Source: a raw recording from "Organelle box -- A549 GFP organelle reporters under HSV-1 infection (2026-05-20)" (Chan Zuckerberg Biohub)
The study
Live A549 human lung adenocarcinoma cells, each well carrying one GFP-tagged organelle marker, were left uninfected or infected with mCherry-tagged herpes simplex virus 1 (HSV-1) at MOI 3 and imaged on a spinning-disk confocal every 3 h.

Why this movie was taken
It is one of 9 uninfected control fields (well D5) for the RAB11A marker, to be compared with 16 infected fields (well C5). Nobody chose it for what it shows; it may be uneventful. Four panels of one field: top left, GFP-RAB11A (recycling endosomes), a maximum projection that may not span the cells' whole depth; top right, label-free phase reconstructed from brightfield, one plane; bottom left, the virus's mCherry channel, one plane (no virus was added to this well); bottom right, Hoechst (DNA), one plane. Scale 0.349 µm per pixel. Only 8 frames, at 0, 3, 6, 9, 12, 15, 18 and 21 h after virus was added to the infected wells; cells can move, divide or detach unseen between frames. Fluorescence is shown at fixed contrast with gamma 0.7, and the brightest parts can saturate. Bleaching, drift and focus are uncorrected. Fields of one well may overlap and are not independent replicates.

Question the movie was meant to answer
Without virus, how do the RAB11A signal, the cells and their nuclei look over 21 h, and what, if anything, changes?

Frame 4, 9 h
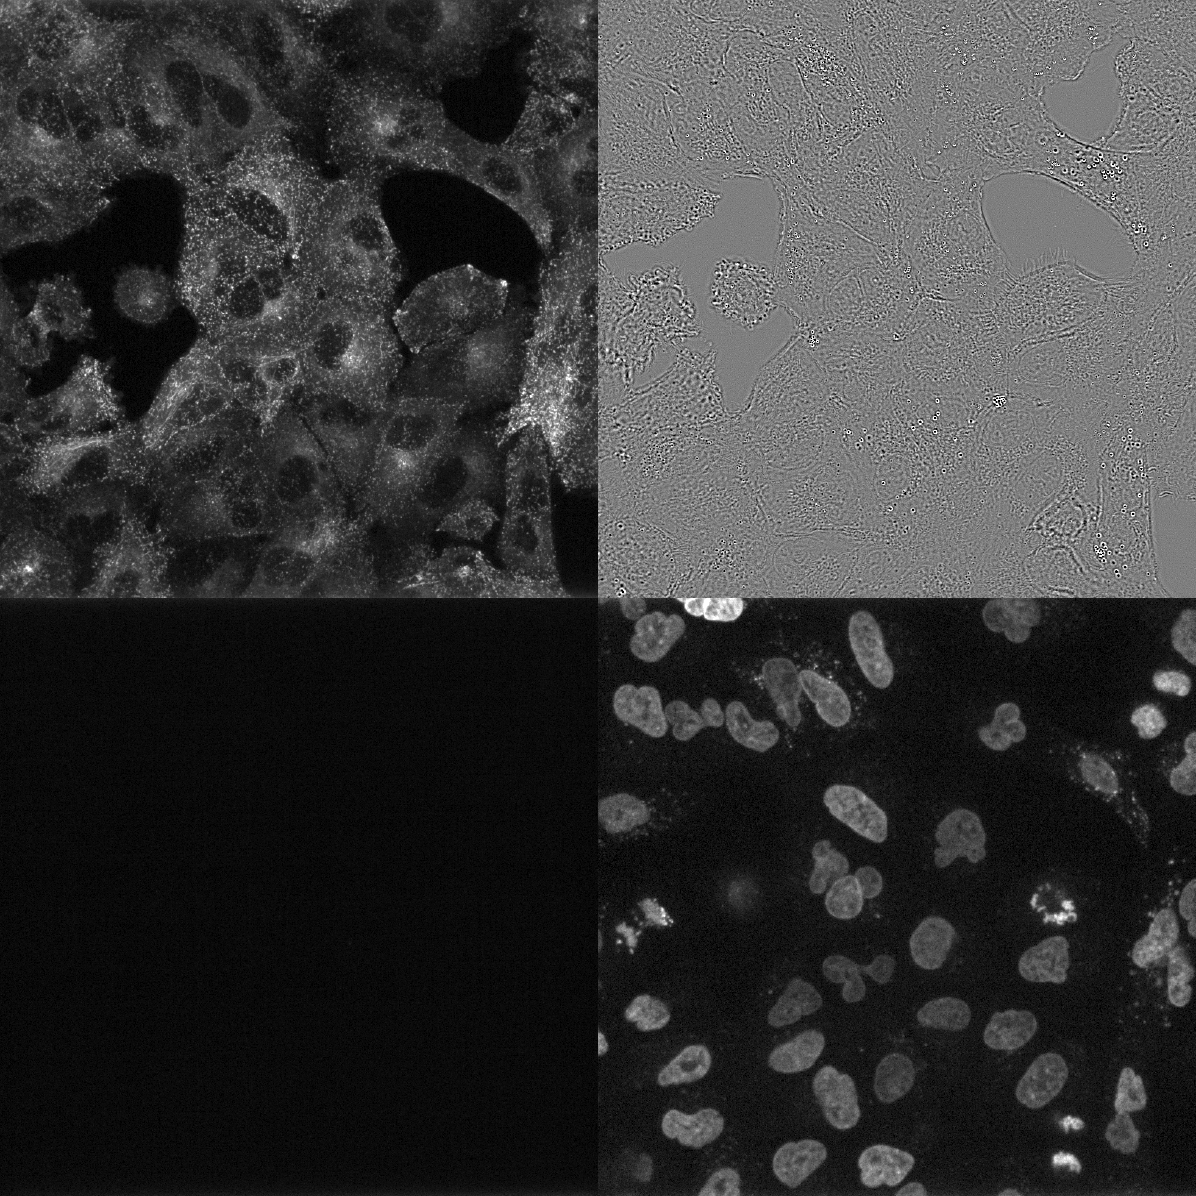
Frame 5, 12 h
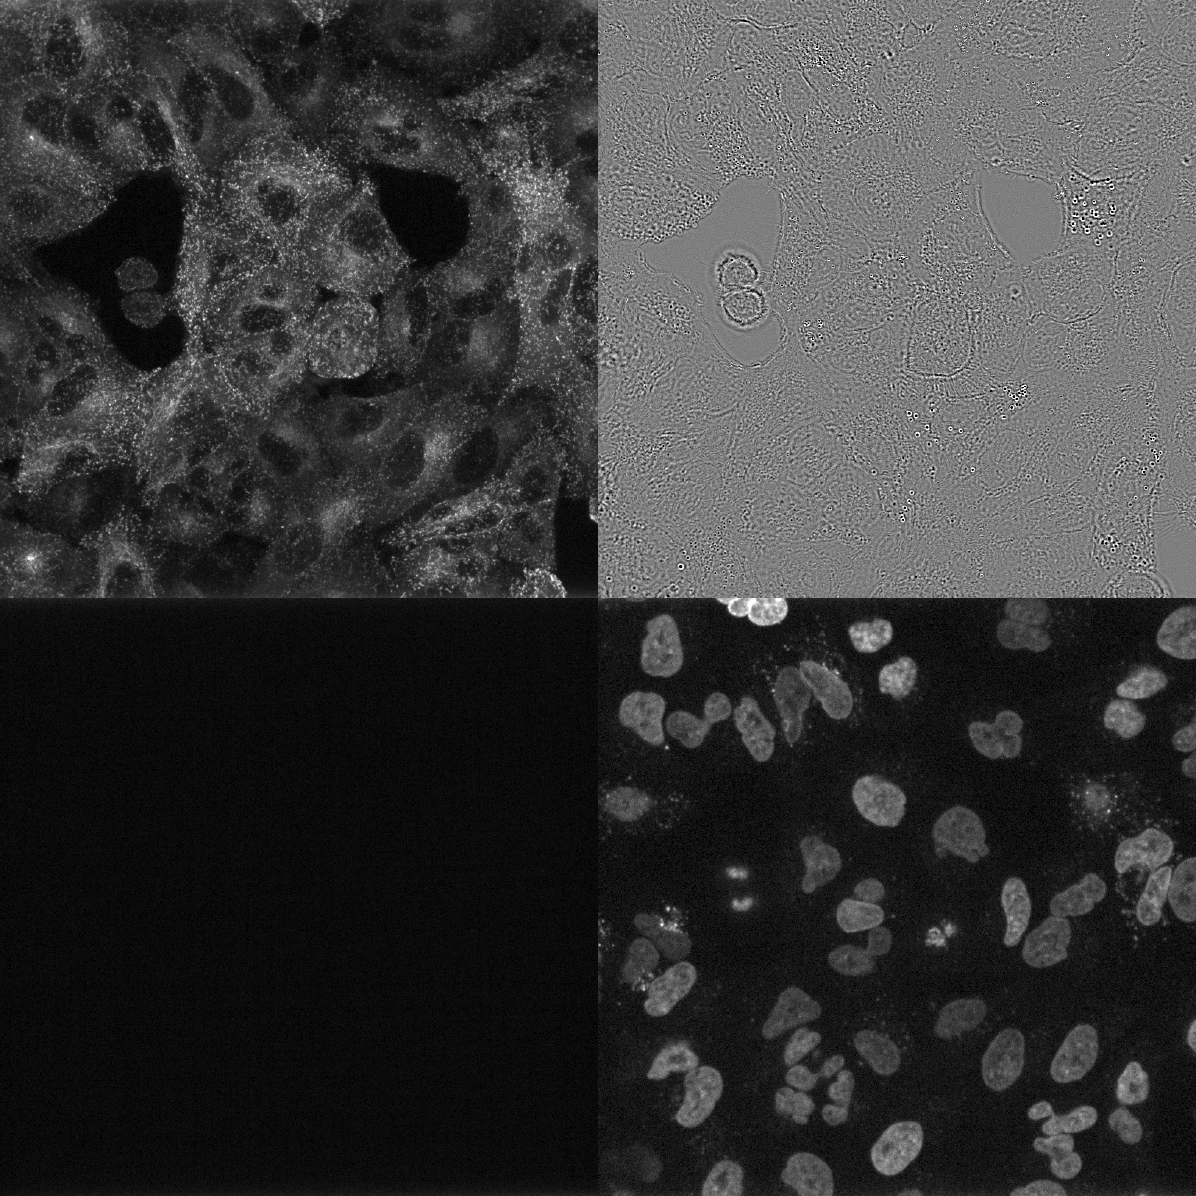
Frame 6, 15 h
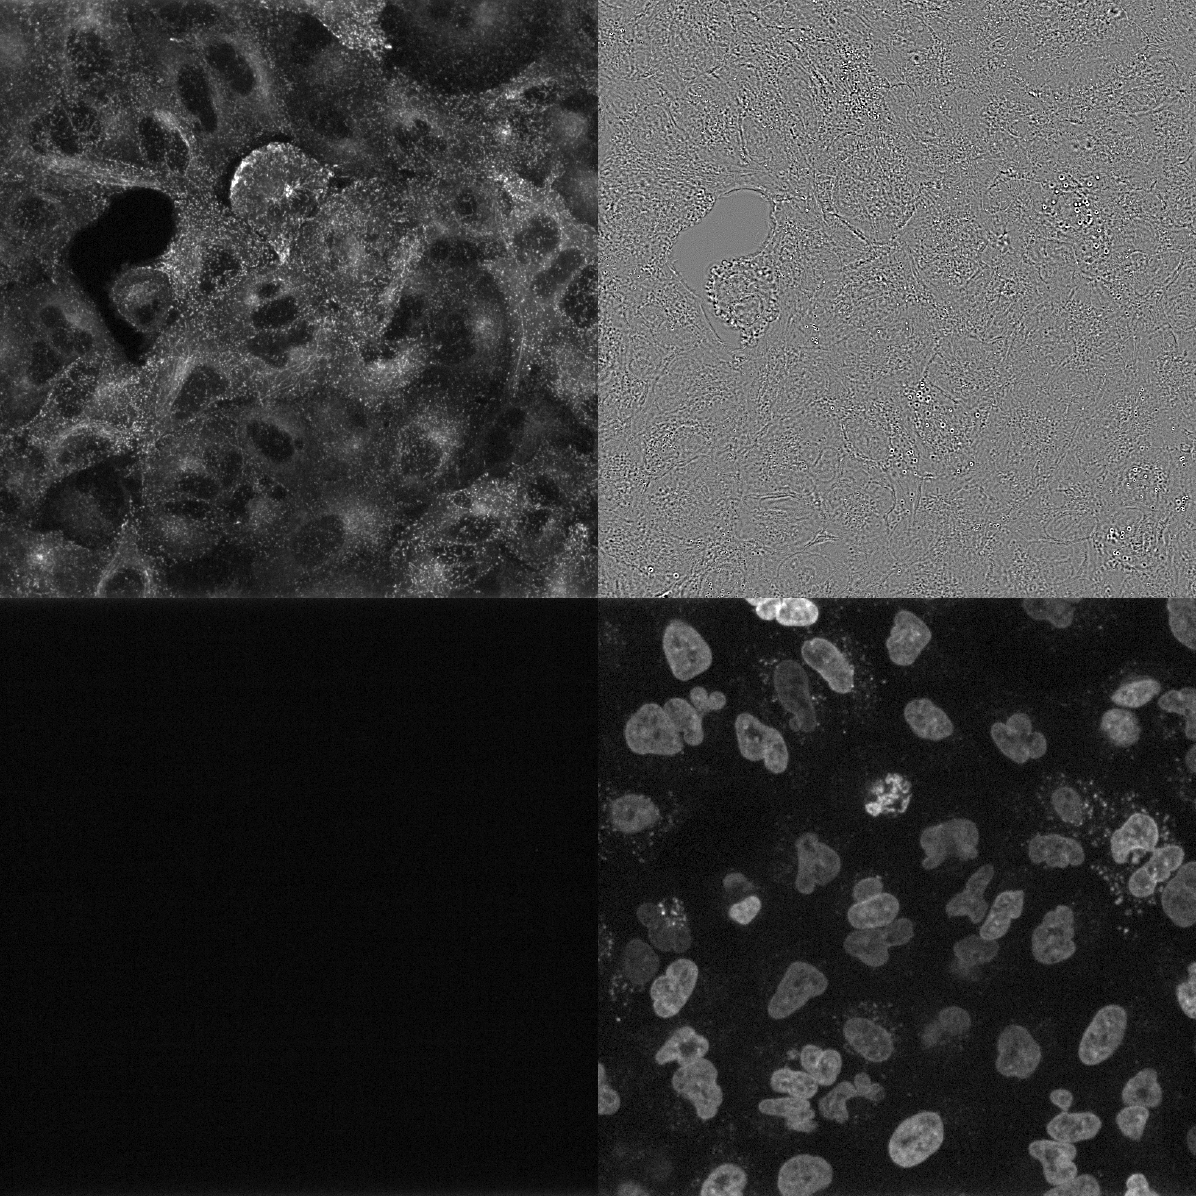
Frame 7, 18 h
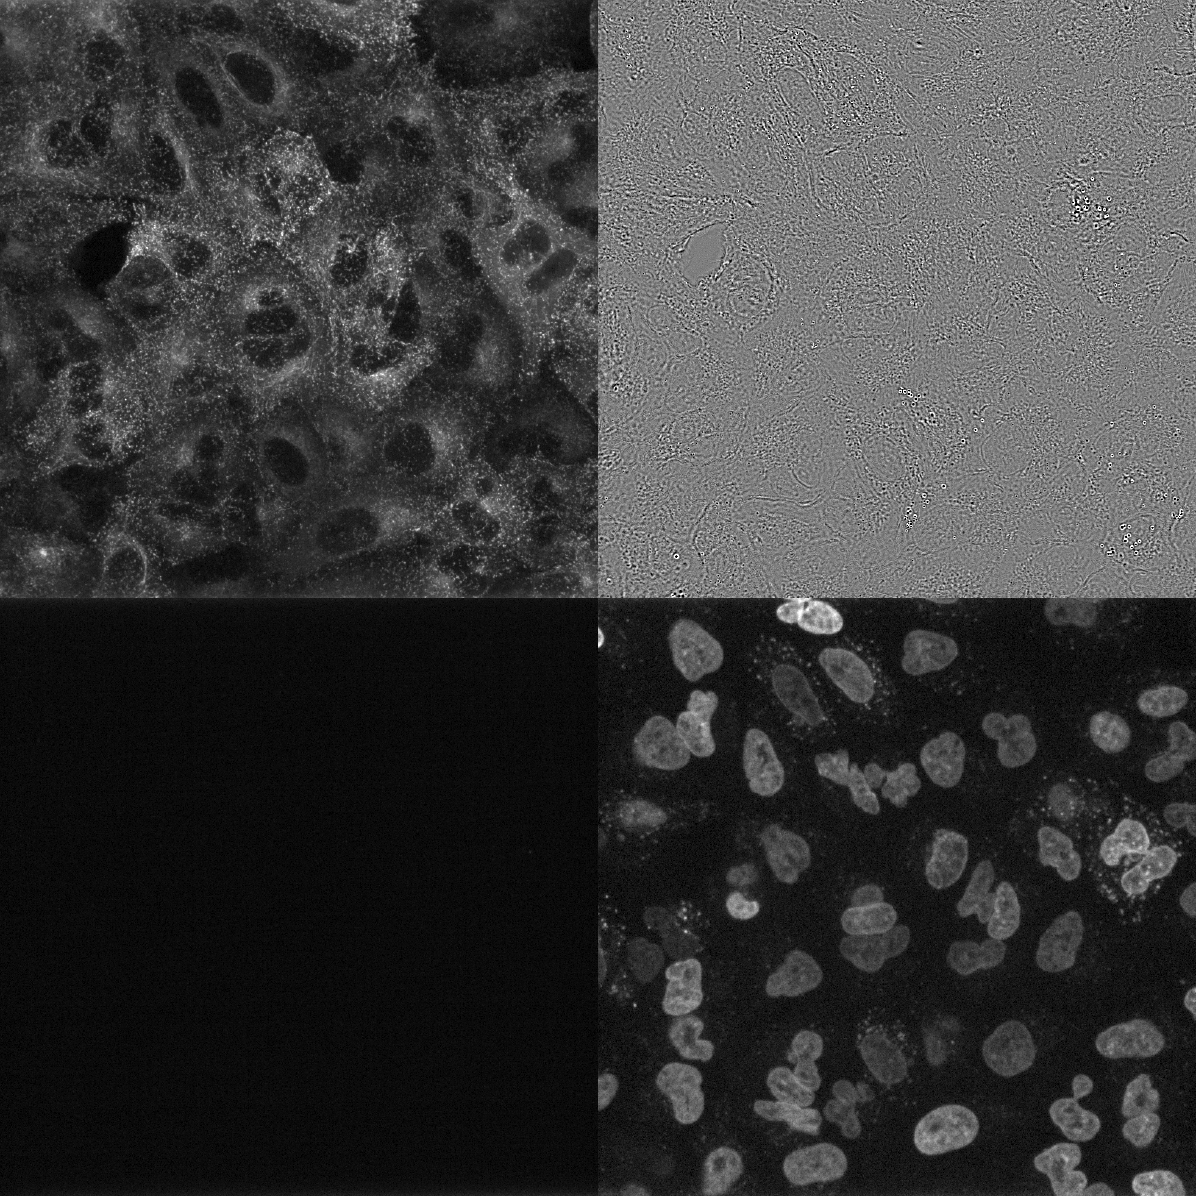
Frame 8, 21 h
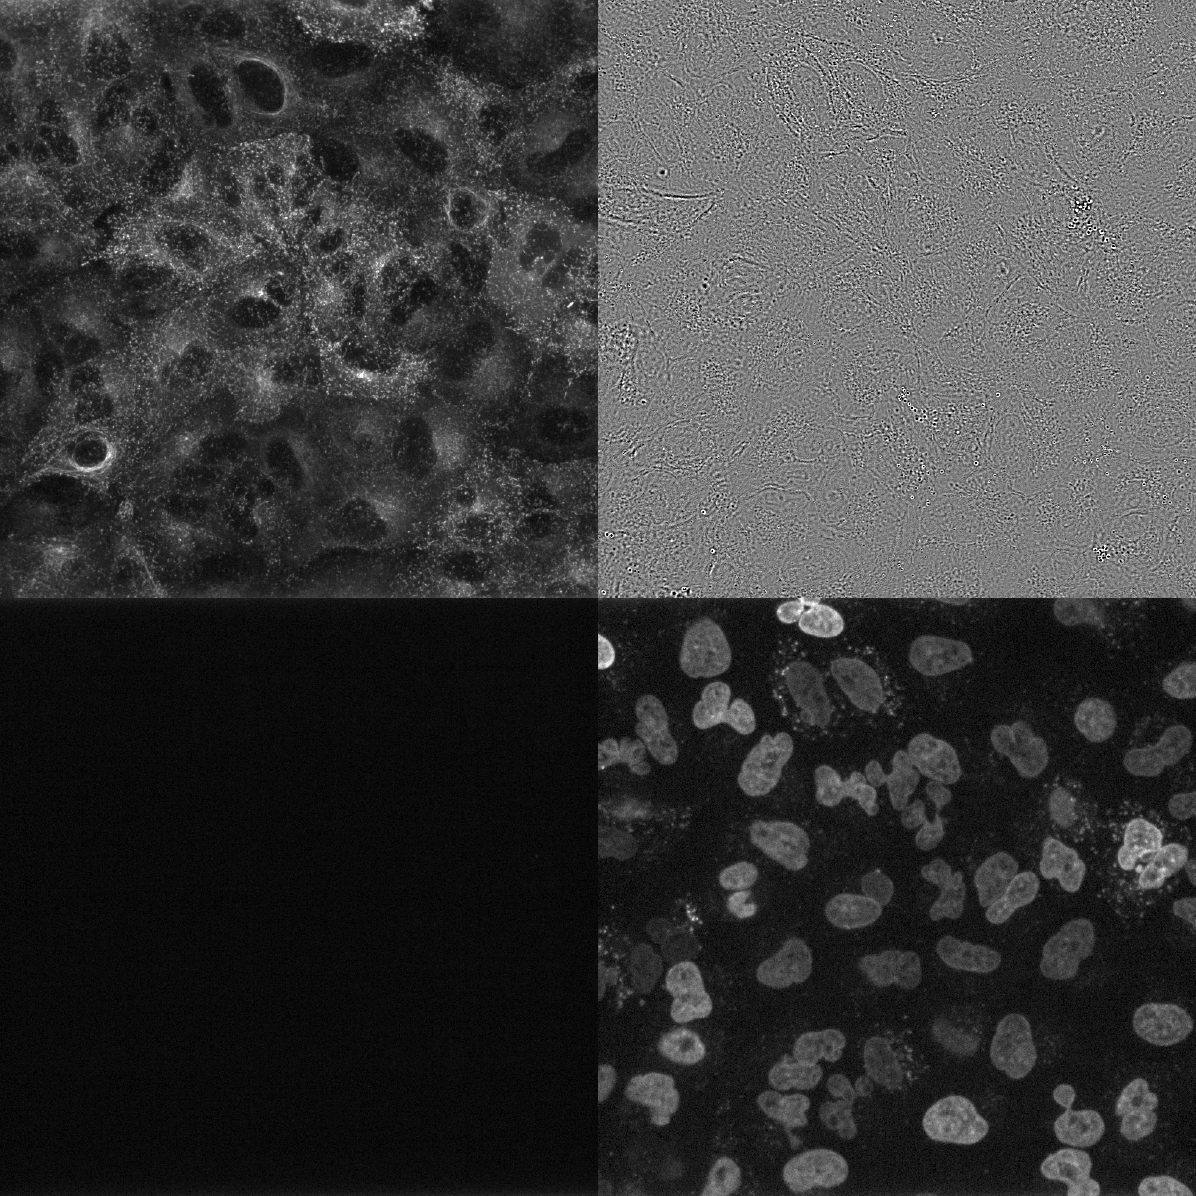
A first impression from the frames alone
Condensed chromosomes are followed by a chain of separate chromatin lobes that persists for at least 3 h. Seen: thread-like condensed chromosomes at 15 h are replaced at 18 h by decondensed lobed pieces in roughly two groups about 17 µm apart. Lobed pieces are still at or near the site at 21 h. Neighbouring nuclei in the same frames stay smooth, so focus alone does not explain it. Inference: chromosome groups were enclosed separately after failed congression, slippage or a multipolar division. It is the clearest case here of a condensed stage caught before a lobed outcome in uninfected cells, so it matters for any reading of nuclear shape in the infected wells.

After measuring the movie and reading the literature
Dividing uninfected cell leaves lobed daughter nuclei
One uninfected lung cancer cell was caught with condensed chromosomes and three hours later its place held two touching groups of lobed nuclei, and strong lobing also followed 3 of 16 other dividing cells scored in four control fields of the same well, 2 of them after a visible two-way split.

The route from condensed chromosomes to lobes cannot be tested here: anaphase, envelope closure and cytokinesis fell inside a 3 h gap, and there is no pole or lamin marker. What follows concerns one target cell and 16 comparison events in one well.

The sequence is real. A smooth nucleus at 12 h is replaced by thread-like condensed chromosomes in a rounded cell at 15 h, and by two lobed groups about 16.7 µm apart at 18 h; the same four lobes are present at 21 h. Drift and saturation do not explain it.

That the lobes are this cell's products is inferred from place and from neighbours: the five nearest nuclei at 15 h each have a plausible match at 18 h, by eye. DNA content agrees, at 1.20 times the mother nucleus, but cannot prove it: 44% of ordinary nearest pairs at 18 h would also fit within 20%, and other divisions gave variable budgets.

'Separate' is undecided. The lobes stay joined up to threshold 0.18, then divide in two, yet one straight profile between them dips deeply, and blur can join neighbours. Hoechst is one slice, so slicing may hide or create gaps; RAB11A is a projection, so its boundaries and poles are unreliable. A further small chain at 21 h cannot be assigned.

The comparison events make this ordinary within the well. Of 16 other condensed or dividing figures, 3 were followed by strong lobing, 1 by a rosette of unclear fate, 6 by mild notches, 4 by smooth nuclei, and 2 were unresolved (not blind). Strong lobing followed 2 of 9 visible two-way anaphase or telophase pairs. One of these, in the same movie, is at least as clear as the target. So slippage or a multipolar spindle is not required, though neither is excluded; the target's lobes can be grouped as two or, less naturally, as three. A roughly bipolar exit into lobed daughters is favoured at about 60%.

Cause is untested. Lobed nuclei exist at the first frame, but dye was already present, and low solidity rises late in one control field, where crowding confounds it. The one infected movie opened showed no clear mitosis, so no claim is made about infection.

The record has no paper. The nearest paper opened reports lobed and fragmented daughters after KIF22 mutation, with defects in 6% of its control divisions. What remains is a caution, limited to this well: lobed nuclei there need not mean infection.

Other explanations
1. Multipolar division, about 18%. For: one irregular chromosome mass, several lobes, the unassigned chain at 21 h, and lobes that can be grouped into near-equal thirds (210, 158+57, 208). Against: division into two pieces at the 0.20 threshold; one RAB11A focus only, which is a weak pole count. Untested without poles.
2. Slippage, or segregation with failed cytokinesis, about 14%. For: groups touch and no boundary is seen. Against: two groups 16.7 µm apart. Failed congression is a cause that could precede any of these routes; it is untested.
3. Lobed neighbours moved in and smooth daughters left, about 5%. For: the DNA sum cannot exclude it, and movement is unseen for 3 h. Against: position and 5 of 5 neighbours matched by eye.
4. Slicing of a folded nucleus in one plane, about 3% as a full account. For: Hoechst is one slice. Against: lobes recur at 18 and 21 h and RAB11A shadows roughly follow them.

Cause: Hoechst or light damage is untested. Lobed nuclei at 0 h show that the film's later exposures are not required, but dye was already present. The low-solidity fraction in the main movie is 0.41 at 0 h and 0.30-0.52 later, with merged nuclei included. It rises in D_5_7 from 0.19-0.30 (0-15 h) to 0.44-0.49 (18-21 h), which could be crowding or damage.

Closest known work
Nearest opened: PMC9302971. Live divisions give 'lobed and fragmented' daughter nuclei in 64-68% with mutant KIF22 and nuclear defects in 6% of KIF22-GFP controls; solidity is used. Same: lobed nuclei after mitosis. Differs: engineered mutants with the anaphase defect seen; here untreated GFP-RAB11A A549, route unseen. What is left as new: only an anecdotal instance in this line.
Others:
- PMC10509460 (opened): SiR-DNA plus light gives anaphase bridges; its discussion cites Hoechst phototoxicity. Another dye; possible cause only.
- PMC10620154 (opened): strong light prolongs mitosis and delays alignment in RPE1; it reports no severe abnormality at its high dose.
- PMC10308086 (opened): nuclear shape and lamina; no match for lobed or lobulated.
- PMC2289843 (abstract only): multipolar cancer mitoses; multipolarity is not shown here.
- PMC7289584 (abstract only): envelope reformation and aberrant nuclei.
- PMC11647624 (abstract only): lobulated cancer nuclei linked to vimentin, not to mitosis.

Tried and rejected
- Drift, saturation and focus as sources: rejected.
- DNA budget as proof of parentage: rejected after a null test, 44% of ordinary nearest pairs fit within 20%.
- Lobe count as proof of separate bodies: inconclusive; threshold scan joins them, one profile dips to 0.119.
- Whole-field solidity as a lobing rate: contaminated by touching nuclei.
- RAB11A or phase boundary as a cytokinesis test: inconclusive.
- RAB11A foci as a pole count: not decisive.
- Chromosome shape as predictor: ring-like E3 is followed by near-smooth nuclei nearby, lineage uncertain.
- Infected comparison: no clear mitotic figure in C_5_10.
- My first draft's statements that the mother had twice most neighbours' DNA and that the lobes were thereby 'very probably' its products: withdrawn. E6, first read as smooth, is rescored as mildly bumpy.

